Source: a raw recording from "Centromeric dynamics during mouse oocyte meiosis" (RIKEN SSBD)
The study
Confocal time-lapses of mouse oocytes in meiosis, on SUMO, PIAS ligases, Sgo2 and PP2A at centromeres, and on centromeric cohesion.

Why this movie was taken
It is one of several recordings of oocytes expressing dominant-negative PIAS tethered to kinetochores through a Rec8 fragment and CENP-C. Judging by the names, the fragment is cleavable in some (including this one, mNeonGreen-PIAS(dn)-Rec8f-CENP-C) and non-cleavable (nc) in others, so the set appears to compare the two. Nobody chose this recording for what it shows. Left panel: fluorescence, a maximum projection of 10 planes 2.6 µm apart; green is mNeonGreen on the fusion, magenta is H2B-mCherry (chromosomes). Right panel: transmitted light, middle plane only. 0.119 µm per pixel, each panel about 30 µm wide. 145 frames, about 5.58 min apart, 0 to 803.1 min. The stage at the first frame is not recorded, and no treatment time is given. Images are smoothed, gamma 0.8, with one fixed contrast per channel, so a weak channel can show mostly background; bleaching is uncorrected. Four frames are missing and black. Jumps of the whole field are probably microscope re-centring. Depth is lost in the projection.
Question the movie was meant to answer (inferred from the record): where is the tethered fusion over time, and how do it and the chromosomes behave during meiosis?

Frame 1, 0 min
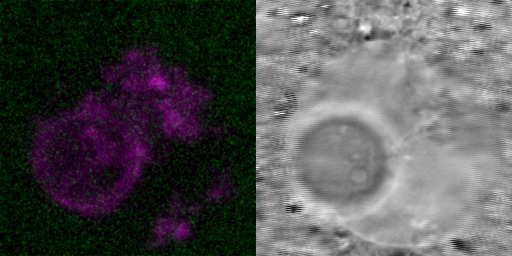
The oocyte is still in prophase I arrest, with its germinal vesicle (the large nucleus) intact: transmitted light shows a smooth-edged nucleus about 25 µm across, holding a dense nucleolus of roughly 10 µm. H2B-mCherry shows decondensed chromatin, wrapped around much of the nucleolus and extending into diffuse clumps through the nucleoplasm. A chromatin shell of this kind is typical of full-grown oocytes that can resume meiosis.

On resumption, the nuclear envelope breaks down, the homologue pairs (bivalents) condense, and a spindle assembles around them. Rec8 cohesin holds bivalents together. In mouse oocytes, separase cleaves Rec8 on the arms at anaphase I, while Sgo2 and PP2A keep centromeric Rec8 dephosphorylated and resistant, so sister chromatids stay paired until meiosis II.

The fusion should use CENP-C to bring dominant-negative PIAS, intended to block local SUMO ligation, to kinetochores. The Rec8 fragment is probably a separase-sensitive link, so loss of mNeonGreen from kinetochores while the chromosomes remain visible could report cleavage.

For now mNeonGreen forms no foci on the chromatin, and its weak signal is about 40% lower over the nucleus than over the surrounding cytoplasm. The fusion is therefore scarce at centromeres, and what is present is probably kept mostly outside the nucleus, although cytoplasmic autofluorescence could add to this difference.

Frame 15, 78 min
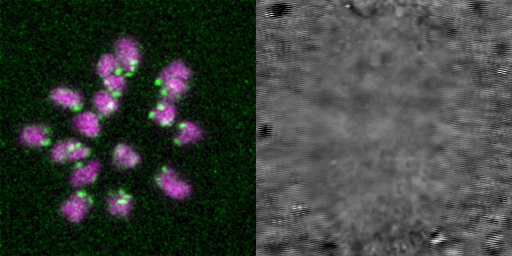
The oocyte has resumed meiosis and entered prometaphase I. Between 6 and 11 min the dense nucleolus and smooth nuclear outline disappear and the perinucleolar chromatin collapses to a small ring, so nuclear envelope breakdown is under way or complete. H2B-mCherry chromatin then condenses into a compact cluster by 28-39 min, resolves into separate bodies by about 50 min, and by 78 min spreads into compact, rod-like bivalents around a nearly empty centre.

The fusion reaches kinetochores between 11 and 28 min, as paired or clustered foci at bivalent ends, where mouse centromeres lie. The weak mNeonGreen haze, lower in the nucleus until 6 min, is even across the field at 11 min, so envelope breakdown probably lets cytoplasmic fusion in, although Cdk1-promoted CENP-C binding or continued translation could contribute. A weaker mNeonGreen haze along the chromatin peaks at about 33-45 min and has fallen by half by 78 min while foci persist, suggesting the tether is becoming more centromere-restricted.

Many foci face inward, as expected if an unseen microtubule ball is pushing chromosome arms outward. Foci remain and bivalents stay intact, so nothing yet indicates separase cleavage.

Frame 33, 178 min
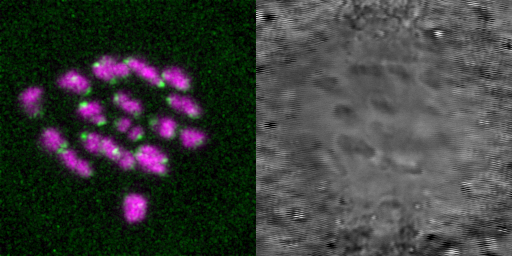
The spindle is probably becoming bipolar, and many bivalents are starting to biorient. Until about 145 min the bivalents stay around a nearly empty centre, many with both homologues' kinetochores facing inward, as expected when chromosomes sit on the surface of a microtubule mass. Between 145 and 162 min they move into that space and lengthen. By 178 min most lie roughly parallel, and several carry fusion foci at opposite ends, so their homologous kinetochores are probably pulled toward opposite poles, with chiasmata and arm cohesion resisting.

Transmitted light now shows chromosomes in a smooth zone, consistent with an organelle-poor spindle. No tight metaphase plate has formed, and at least one bivalent lies well outside the group. Two small, nearly separate bodies near the centre could be a stretched small bivalent with a thin link, or homologues that have come apart.

Foci look somewhat dimmer but persist, which bleaching could explain. There is no sign of anaphase or wholesale tether cleavage.

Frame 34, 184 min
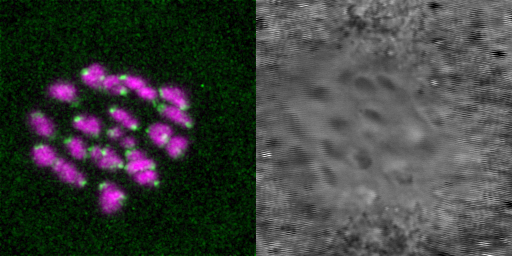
The bivalents continue to biorient as the stragglers congress, so kinetochore-microtubule forces are probably strengthening on a spindle that is becoming bipolar. Measured against the group, the bivalent that lay well outside it moves about 2-3 µm inward in under 6 min, and one at the opposite margin also closes in. Lateral transport along microtubules or end-on pulling could each do this; with no microtubule label, the frames cannot separate them.

More bivalents now carry fusion foci at opposite ends, most clearly a slender central one, and their long axes mostly share one direction, probably the spindle axis. They are still spread along it rather than gathered on a plate.

The two small central bodies travel together and stay about 2 µm apart along that same axis. This favours a stretched small bivalent with a thin link, though it does not rule out separated homologues. The kinetochore foci persist, so the tether shows no wholesale cleavage.

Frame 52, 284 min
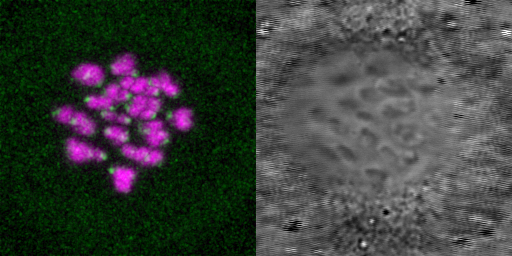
The oocyte stays in prometaphase I: bivalents keep shuffling on the spindle but do not align, about 4.5 h after envelope breakdown. The group tightens only modestly, from roughly 19 to 17 µm across, and no plate forms. Bivalents repeatedly crowd and separate between 201 and 284 min, probably as kinetochore attachments are made, lost and corrected.

Two outer bivalents still lie apart at 218-251 min, so the inward shift noted at 184 min was not yet lasting congression. One then rejoins the margin by 268 min. The other often shows its fusion foci on the side nearest the group, its arms pointing outward, as expected at a spindle's edge.

Many long axes stay roughly parallel, which argues for a maintained spindle axis, although tilt could exaggerate the spread in projection. A slender central body with foci near its ends may be the small pair seen earlier, favouring a stretched bivalent, but crowding breaks the tracking.

The fusion foci dim further but persist, so neither anaphase nor wholesale tether cleavage is evident. The slow alignment cannot be attributed to the fusion without a control.

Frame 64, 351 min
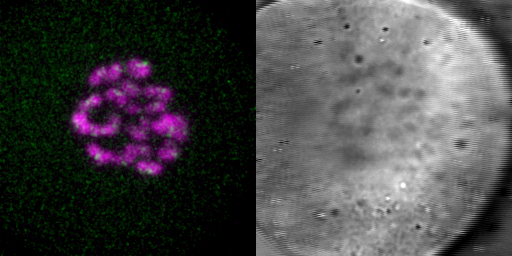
The oocyte has gone through anaphase I: the homologues have lost their link, and the chromosomes have segregated. Up to 329 min the bivalents drew into a tighter group with nearly parallel long axes, but they still spread about 14 µm along that shared axis, and a bivalent at the spindle's edge kept its foci toward the group. By 335 min the bivalents had come apart into many smaller bodies and the group had stretched to about 20 µm; by 340 min two sets lay at least 13 µm apart along the same axis, supporting its earlier reading as the spindle axis. Separase presumably cleaved arm Rec8, letting kinetochore pulling and spindle elongation part the sets.

Anaphase thus began about 5.3-5.5 h after envelope breakdown, from a loose plate. In five sibling recordings, with cleavable or non-cleavable fragments, it came about 6-8 h after breakdown, so checkpoint restraint may have been weak here, but a single oocyte and the lack of a fusion-free control limit this.

At 351 min only one set is in view, near the cortex, in what may be a forming polar body.

mNeonGreen foci lose about half their brightness as the homologues part at 335-340 min, then partly recover by 351 min. Partial tether cleavage fits, yet H2B-mCherry dims in the same frames and oocytes carrying the non-cleavable fragment show a similar dip, so focus and chromosome movement probably contribute. Whether sister chromatids remain paired cannot be resolved.

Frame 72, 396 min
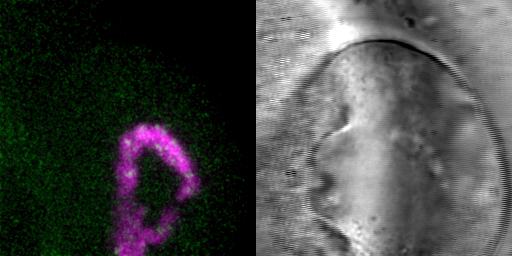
The oocyte is passing from late anaphase into telophase I, and cytokinesis has begun around the chromosome set in view. At 357-368 min its chromosomes form a ring around a hollow centre, much as dyads often surround the spindle axis in mouse anaphase I. The ring's outline changes strongly up to 385 min, when it is a narrow bar, probably mostly because the set tilts to an edge-on view. From 379 min neighbouring chromosomes merge into a nearly continuous, looped band, so the chromatin is packing together.

The set lies close under a rounded margin of the cell, with no clear membrane boundary cutting it off through 379 min. From 385 min a curved membrane fold lies beside it, and by 396 min a deeply indented boundary partly encloses a broad lobe. An actomyosin furrow is the likely cause; the lobe could be a forming polar body, but its identity is not yet settled.

Clear mNeonGreen foci at 357-379 min, many on the outer margins, argue against wholesale tether cleavage at anaphase onset. Sgo2-PP2A protection or incomplete cleavage could explain this. Fainter foci by 396 min could reflect slow loss, bleaching or focus.

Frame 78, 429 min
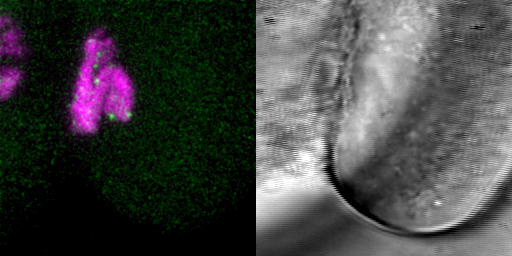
The oocyte is in telophase I, and cytokinesis is dividing it between the segregated chromosome sets. A second set comes into view about 10 µm from the tracked one. The membrane boundary lies between them and deepens into a cleft at the cell margin, which supports furrowing; whether the cells are fully sealed apart is unclear. The tracked set occupies a lobe more than 20 µm wide, so it may be the oocyte or a large polar body.

The tracked chromosomes stay looped until 407 min. From 413 min they form a dense, kinked band, and by 429 min closely packed limbs. Spindle disassembly and chromatin clumping could cause this, although rotation to an edge-on view may contribute. Mouse oocytes normally enter meiosis II without rebuilding a nucleus.

Distinct fusion foci at chromatin edges and between limbs at 429 min weaken the suggestion of slow loss at 396 min. Some tether therefore survives anaphase I, whether through protection, incomplete cleavage or reloading.

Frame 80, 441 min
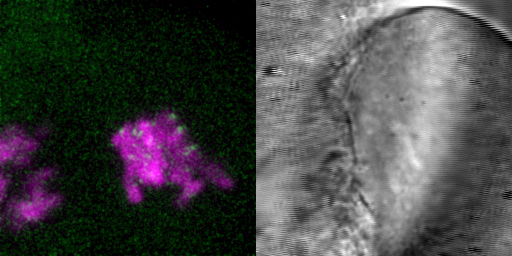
The tracked chromosomes remain a condensed telophase I mass whose shape is changing. At 435 min they form a thick, folded band, but one end frays into separate strands. By 441 min they are a broad, textured mass with several chromosome arms projecting from it. Tilting of a flat band to face the viewer could account for much of the broadening, although remaining microtubules pushing or pulling on the dyads could loosen them too.

Fusion foci are seen mostly along one side of the mass, some in close pairs. These pairs could be sister kinetochores, or neighbouring dyads. The foci again show that tether survives anaphase I, though reloading remains possible.

The second set also appears as separate pieces across a thin membrane line extending from the cell margin. Division is therefore well advanced, but complete sealing is not shown. The cytoplasmic mNeonGreen haze is about twice as strong on the second set's side, as expected if that side is the thick oocyte and the tracked set lies in a thinner polar body.

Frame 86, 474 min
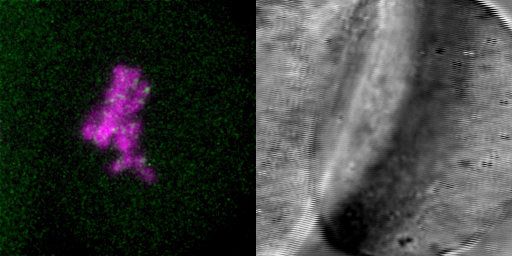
The two daughter cells of meiosis I are separating further. The membrane between the chromosome sets, broken and rough at 441 min, is a nearly continuous line down to a sharp cleft at the cell margin by 452-457 min, then blurs, probably because it tilts or leaves focus. Abscission is still not shown.

The chromosome sets may be diverging. By 452 min the tracked set's broad mass has narrowed into an elongated clump with a forked tail, and it changes little afterward, which favours tilting of a flat clump over true loosening. Across the boundary, the second set shows discrete pieces and an uneven row before leaving view. The tracked lobe's rounded margin, and a cytoplasmic mNeonGreen haze about half as strong as on the other side, suggest that it is a large polar body, with the oocyte's dyads perhaps regaining a spindle.

A few fusion foci persist on the tracked chromosomes over 2 h after anaphase onset, so some tether remains or has been reloaded.

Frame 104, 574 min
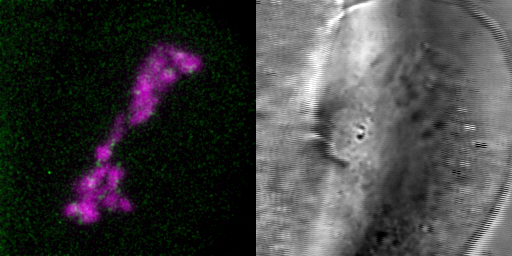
The chromatin in the presumed polar body is pulling or being pushed into two groups. The clump loosens into discrete lobes and arms by 491-508 min, then narrows at its middle by 524 min, and a gap is visible at 541 min. Its span grows from about 14 to 25 µm, fastest around 508-524 min. A slender chromosome arm now reaches almost from one group to the other, so they may still be linked. Tilt could exaggerate the lengthening, but probably does not explain all of it.

Residual spindle microtubules or cortical deformation could drive this: a curved membrane fold appears beside the chromosomes from 508 min and shifts along the boundary, while the lobe rounds up. The split is uneven and has no preceding plate, which argues against an ordered meiosis II anaphase.

Fusion foci, though faint, persist in both groups about 4 h after anaphase onset. Some tether thus remains or is reloaded; whether sister chromatids have separated cannot be told.

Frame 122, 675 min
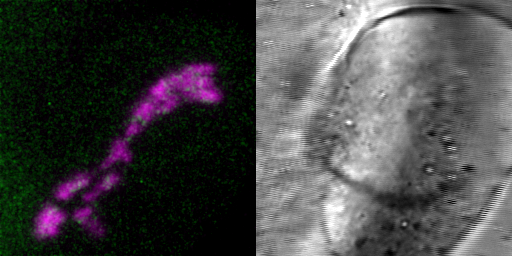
The presumed polar body may be folding or constricting across its middle, while its chromosomes stretch past the fold. At 591 min a nearly complete membrane line crosses the cell and meets a notch in its outer margin. One chromosome group lies within the rounded lobe and the other appears beyond it, with a chromatin thread between. The line fades in some frames and is partial at 675 min, so a sealed partition is not shown; a single transmitted plane against a projection also leaves the crossing uncertain.

The chromosome span grows slowly, from about 25 to 29 µm. The outer group breaks into discrete short bodies by 641 min, perhaps individual dyads or chromatids, while the other stretches into a curved band. Intermediate bodies still join them, so the 541 min gap was not a clean split. Cortical contraction or residual microtubules could cause this ragged stringing-out, which still does not resemble an ordered anaphase II.

The chromatin stays condensed without rebuilding a nucleus. Faint fusion foci persist on both groups, so some tether remains or is reloaded.

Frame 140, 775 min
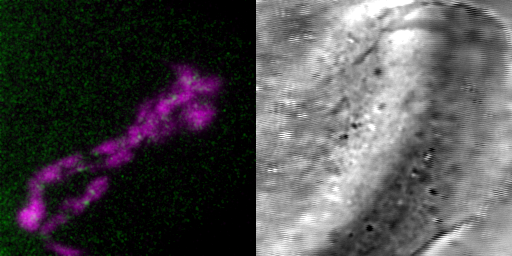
The chromosomes in the presumed polar body are being strung out rather than divided into two sets. Their span grows little, and the slender chromatin link between the groups thins or fades but repeatedly reappears. From about 708 min, the separate outer bodies draw out into chains joined end to end, while one body drifts farther outward. The inner group's curved band loosens into a fork with a distinct side lobe by 742 min. Slow cytoplasmic flow, cortical forces or residual microtubules could all do this; no plate or synchronous separation suggests an ordered anaphase II.

The crossing membrane line comes and goes and is not evident at 775 min, so the compartment-forming constriction suggested at 675 min now looks doubtful; it may be a shifting fold.

Faint fusion foci persist over 7 h after anaphase onset, several at junctions between bodies. Mouse centromeres lie near chromosome ends, so neighbouring dyads or separating sisters may meet there, but the frames cannot distinguish these. Chromatin stays condensed, without a visible nucleus.

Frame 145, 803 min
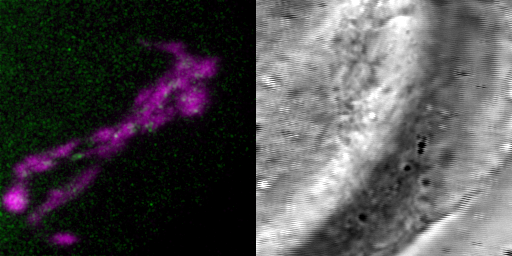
The chromosomes in the presumed polar body remain condensed and are still being drawn into strands, without an ordered second division. Their overall span grows only slightly (about 29 to 30 µm), but the outer group's two chains straighten and run more nearly parallel to the main axis, and a slender arm extends from the inner group's fork. Weak tension from residual microtubules or cytoplasmic flow could do this, although tilt may contribute. The dense outer body rounds up, and its neck to the chain narrows by 792-798 min. It could be local chromatin compaction or several chromosomes seen end-on; one body does not show that the cell is dying.

A persistent fusion focus sits in the H2B-poor gap between the groups, so centromeric material may form part of the link. Other faint foci remain almost 8 h after anaphase onset, again arguing against complete tether loss, though reloading and cleavage cannot be separated. Chromatin this long needs an unusually large or flattened polar body. The compartment still shows much weaker cytoplasmic mNeonGreen haze than its neighbour, as a thin cell beside the oocyte would, and its chromosomes form no meiosis II spindle array, so a large polar body remains the best reading, though its full outline is never in view.

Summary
Mouse oocytes resume meiosis by dissolving the germinal vesicle. Kinetochores and microtubules then biorient the bivalents against Rec8 arm cohesion until separase presumably cuts it. Here the nucleus and nucleolus disappeared between 6 and 11 min, and bivalents condensed and resolved by about 50 min. They stayed around a nearly empty centre until about 145 min, then moved inward and began to biorient. At 184 min many lay roughly parallel, several with fusion foci at opposite ends, but alignment stayed loose. Homologues began to separate between 329 and 335 min, about 5.3-5.5 h after envelope breakdown. A membrane fold appeared beside the tracked set from 385 min and a boundary lay between the two sets by 429 min, though sealing was never shown. The tracked chromosomes packed together, then from about 491 min were drawn into linked groups, reaching about 30 µm by 803 min. They stayed condensed without a visible nucleus or an ordered second division. Their compartment is probably a large polar body: from 441 min its cytoplasmic mNeonGreen haze is half or less of that across the boundary, and a sibling oocyte shows a similar large polar body with scattered condensed chromosomes.

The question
Partly answered. The fusion is weaker over the nucleus than the cytoplasm at 0-6 min, concentrates at bivalent ends between 11 and 28 min, and marks kinetochore positions through prometaphase I. Foci dim gradually while the cytoplasmic haze rises, so bleaching alone is an incomplete explanation. They drop by about half as homologues part at 335-340 min, partly recover, and persist on the separated chromosomes, clearly at 357-379, 429 and 441 min and faintly at 574-803 min. Complete tether loss at anaphase I is therefore unlikely. Two siblings with the non-cleavable fragment show a similar dip and recovery, so the dip does not by itself report cleavage. Partial cleavage, Sgo2-PP2A protection, reloading and focus cannot be separated. Chromosome behaviour is clear as far as homologue separation; the second set is only glimpsed afterward, and sister cohesion cannot be judged. Without a fusion-free control, neither loose alignment nor later stringing can be attributed to PIAS inhibition.

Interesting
1. Anaphase I began from bivalents still spread about 14 µm along the spindle axis, and earlier than in five sibling oocytes (about 6-8 h after breakdown). Checkpoint restraint may be weak, or oocytes may simply vary. Confidence is high for poor alignment, low for the cause. Image Mad2 and securin or cyclin B1 with fusion-free controls, and test Mps1 inhibition.

2. After division, condensed chromosomes in the probable polar body were strung out for hours without a plate (491-803 min). Residual microtubules, cortical forces or flow could pull chromatin whose cohesion or compaction is altered, or a polar body may lack a working spindle. Confidence is high for elongation, though tilt may exaggerate it; low for mechanism. Label tubulin and membrane in the whole cell, depolymerise microtubules or actin acutely, and count chromatids in spreads.

3. A fusion focus lies in the H2B-poor gap between groups at 803 min. Stretched centromeric chromatin may contribute to the link, or projection may superimpose a separate focus. Confidence is low. Use high-resolution 3D imaging with independent centromere and DNA labels, then cut the link by laser and look for recoil.

